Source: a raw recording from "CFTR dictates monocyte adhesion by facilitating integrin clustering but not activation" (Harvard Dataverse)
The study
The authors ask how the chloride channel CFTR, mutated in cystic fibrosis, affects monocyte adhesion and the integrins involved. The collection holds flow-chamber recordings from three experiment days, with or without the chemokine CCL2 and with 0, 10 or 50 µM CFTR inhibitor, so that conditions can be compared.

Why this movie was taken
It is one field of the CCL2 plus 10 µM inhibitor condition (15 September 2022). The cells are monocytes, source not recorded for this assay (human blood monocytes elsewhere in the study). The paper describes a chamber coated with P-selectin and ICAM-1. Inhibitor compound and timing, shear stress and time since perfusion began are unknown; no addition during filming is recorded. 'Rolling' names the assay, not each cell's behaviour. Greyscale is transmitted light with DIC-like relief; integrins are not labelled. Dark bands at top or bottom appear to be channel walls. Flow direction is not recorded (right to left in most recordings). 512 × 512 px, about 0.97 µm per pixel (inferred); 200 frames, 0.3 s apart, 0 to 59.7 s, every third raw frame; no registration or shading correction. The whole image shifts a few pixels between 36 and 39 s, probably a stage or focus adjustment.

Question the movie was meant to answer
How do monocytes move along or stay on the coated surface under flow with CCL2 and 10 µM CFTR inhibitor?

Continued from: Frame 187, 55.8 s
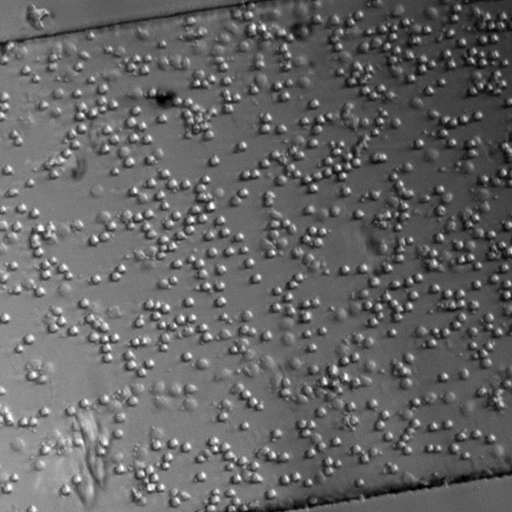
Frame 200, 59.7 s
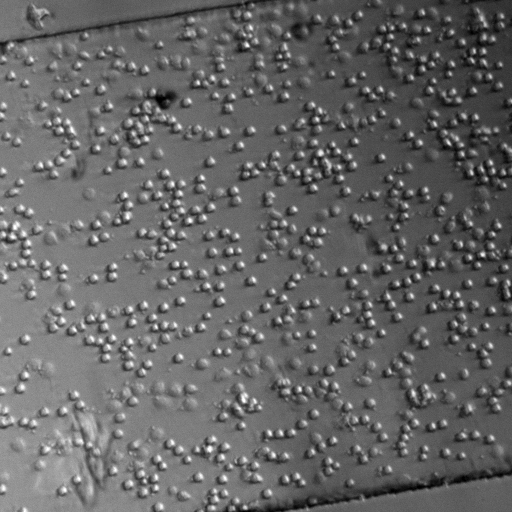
Hold and release still alternate in monocyte groups as the recording ends, and several recaptures just described prove temporary. In the lower half, the clump that had slowed to about 4 µm/s draws into a loose row by 58.5 s, then splits. Its leading part averages roughly 25 µm/s and packs against slow cells downstream, while others lag, probably held by bonds of their own. Toward the upper wall, a tight group tilts, bunches and slips about 60 µm, with a row of slow cells behind it, either shed or attached earlier. A second group of about seven or eight cells breaks loose behind it at 58.8 s as a smear, covers about 55 µm within 0.6 s and stops against the first, so a braked group can itself catch the next one.

The slanted line in mid-channel resolves into a chain that joins the dense group. The group creeps only a few µm/s and stays packed, which favours tethering or obstruction over blur alone.

Most singles still creep at 1-2 µm/s or stay put, and flat-looking cells hold their places. This field therefore shows persistent slow adhesion alongside intermittent group rolling; whether CFTR inhibition shapes that balance requires the other conditions.

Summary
Monocytes leave flowing blood by rolling on short-lived P-selectin-PSGL-1 bonds, then arresting when chemokine signals such as CCL2 activate integrins that bind ICAM-1. In this chamber several hundred cells were already on the surface at 0 s. Throughout the minute, compact cells mostly crept or stayed put: over 4.5 s stretches about 55% were stationary, and the moving ones had a median speed near 1.3 µm/s, often stopping and restarting. Paler, flat-looking cells held their places.

Monocyte groups behaved differently, alternating between hold and release, probably because shared drag overloads the few cells touching the coating. Groups braked among attached cells (8.4 s, 31.8-34.5 s, 54-55.8 s), but also after passing them (27.9 s). They left cells behind (12-18 s), sometimes merged (22 s), and sometimes only crowded together (37.5-38.4 s). Freed clumps repeatedly peaked near 270 µm/s (33.9-34.2, 42.3-42.6, 48.9-49.2 and 49.5-49.8 s), and the first was out of sight by 34.5 s. The last removed roughly ten attached cells by 51.6 s. A single cell could also slip about 30 µm and be recaptured (54.6-55.2 s). The final frames still show both slow adhesion and group rolling.

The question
The movie answers the descriptive question partly. In CCL2 with 10 µM inhibitor, many single monocytes creep at about 1-2 µm/s beside stationary ones, as first seen between 0 and 4.5 s and still at 59.7 s. Groups move in jumps and pauses, clearest at 9.0-10.5, 42.3-43.5 and 48.6-51.3 s. Adhesion therefore persists in this condition, but the movie alone cannot show whether CFTR inhibition weakens, strengthens or leaves it unchanged. Measured the same way, another field of this condition had about 60% stationary stretches. Single fields without CCL2 (0 or 10 µM inhibitor) and with CCL2 plus 50 µM had only about 10%, with moving cells at 2.2-2.4 µm/s. That fits CCL2 promoting arrest and the higher dose opposing it. However, these are one field per condition at lower cell density, shear is unknown, and no CCL2 field without inhibitor was compared, so any effect of 10 µM itself remains open. Stationary cells cannot be assigned to particular integrins, and crowding makes cell counts and individual tracks uncertain.

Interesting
1. Slow monocytes often line up across the flow, in columns and arches (34.5 and 42.3 s). Attached cells may catch arrivals through L-selectin-PSGL-1 tethers, or simply obstruct them. The pattern is clear by eye but not quantified, and its cause is uncertain. L-selectin blockade and lower cell density would separate these explanations.

2. A fast aggregate clears attached cells locally (50.7-51.6 s), whereas an earlier one, with a similar peak speed, spares a triad and a four-cell group (42.3-43.5 s). Collisions might sort cells by bond strength, or clump size and height may decide. I am fairly sure of the loss, but not of its mechanism. Tracking labelled cells, with integrin-activation reporters and controlled clump sizes, would test this.

3. Flat-looking cells barely move (median about 0.1 µm/s or less) while compact neighbours creep. They may be spread and integrin-anchored, or damaged and stuck. Their stability is fairly certain; their identity is not. Viability dye, interference reflection microscopy and β2-integrin blockade would distinguish these.

